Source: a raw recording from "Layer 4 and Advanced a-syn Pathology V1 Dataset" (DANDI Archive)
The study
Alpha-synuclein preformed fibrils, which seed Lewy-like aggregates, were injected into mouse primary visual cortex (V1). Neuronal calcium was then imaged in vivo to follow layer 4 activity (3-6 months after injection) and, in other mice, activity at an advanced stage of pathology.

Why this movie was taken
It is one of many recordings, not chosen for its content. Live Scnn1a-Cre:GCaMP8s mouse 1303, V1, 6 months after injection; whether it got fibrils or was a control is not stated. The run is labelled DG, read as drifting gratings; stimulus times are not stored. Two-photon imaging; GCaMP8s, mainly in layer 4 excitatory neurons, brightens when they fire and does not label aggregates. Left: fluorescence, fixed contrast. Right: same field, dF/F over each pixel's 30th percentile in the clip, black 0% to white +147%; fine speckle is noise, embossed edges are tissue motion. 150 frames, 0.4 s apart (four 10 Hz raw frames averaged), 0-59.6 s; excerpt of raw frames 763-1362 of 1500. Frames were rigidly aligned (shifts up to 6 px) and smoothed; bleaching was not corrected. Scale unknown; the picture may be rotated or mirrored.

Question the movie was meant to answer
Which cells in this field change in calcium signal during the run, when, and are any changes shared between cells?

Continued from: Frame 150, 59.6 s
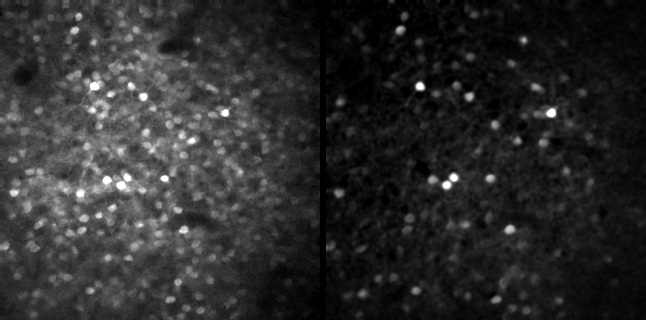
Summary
Layer 4 excitatory neurons of mouse V1 combine thalamic input with excitation from one another. When they spike, calcium enters and GCaMP8s brightens, then dims as calcium is cleared. Here a field-wide neuropil signal, the summed calcium of dendrites and axons, rose and fell by roughly a tenth about every 4 s (lifts near 10.4, 14.4, 18.4, 22.4, 26.0, 30.0, 34.4, 38.0, 42.0, 46.8, 50.0 and 58.4 s, with a few extra ones). On each lift a different, partly overlapping set of somata joined, while most stayed near baseline. Activity grew through the excerpt: about 3 of 179 tracked somata stood clearly above their surroundings at a time before 30 s, about 13 from 34.4 to 50 s and about 23 after that. One upper-left soma flared at 30.4 s and stayed high for over 15 s; a second switched on from 34.4 s. Both dipped and rebounded with the cycle, declined from about 48 s, and fired again from about 53 s. A mid-field row then led from 51.6 to about 57 s, and an upper-left group that included both dominant cells formed and faded between 53.2 and 55.2 s. A staggered onset at 58.4–59.6 s ended the excerpt.

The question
The movie answers this partly. Which cells change, and when, is clear for the strongest ones: the dominant upper-left pair (32.4 and 46.8 s), the mid-field row (52.0 s) and the final group (59.6 s). Changes are shared: soma onsets, measured against their own surroundings, cluster on the same 4 s cycle as the neuropil, although members start and stop separately. Regular grating presentations are the probable cause. A similar cycle appears in another gratings run of this mouse and in gratings runs of three other mice, but not in this mouse's spontaneous run. Focus shifts do not explain it, because cell outlines are unchanged across the lifts; real displacement occurs only around 51–52.5 s, when neuropil is also highest. Without stimulus times or treatment, the movie cannot show grating tuning or any synuclein effect.

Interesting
1. The 4 s cycle is clearer in neuropil than in any single soma. In layer 2/3 of mouse V1, neuropil answers moving gratings more reliably than nearby cells (PMC5519560). I am confident of the rhythm and fairly confident that it is visual. Stimulus time stamps, or a run on a grey screen, would settle it.

2. Two neurons stayed high for over 10 s and later fired again. Their rebounds at 34.4, 38.0 and 46.8 s point to repeated drive more than slow clearance. Pathological hyperactivity is possible, since fibril-seeded mice show raised layer 2/3 activity in somatosensory cortex (PMC8643497), but nothing here tests it. Matching such cells to phospho-synuclein staining, in fibril and control mice, would.

3. Neighbours often diverged, as in the touching upper-left pair by 56.4 s and the mid-field row at 52.8 s, yet two mid-field cells fell and recovered in step around 41.6 s. They may share input but differ in tuning or inhibition. Stimulus-aligned tuning and trial-by-trial correlations, with neuropil correction, would test this. The growth in activity and the movement at 51–52 s could reflect arousal, which pupil and running records would show.

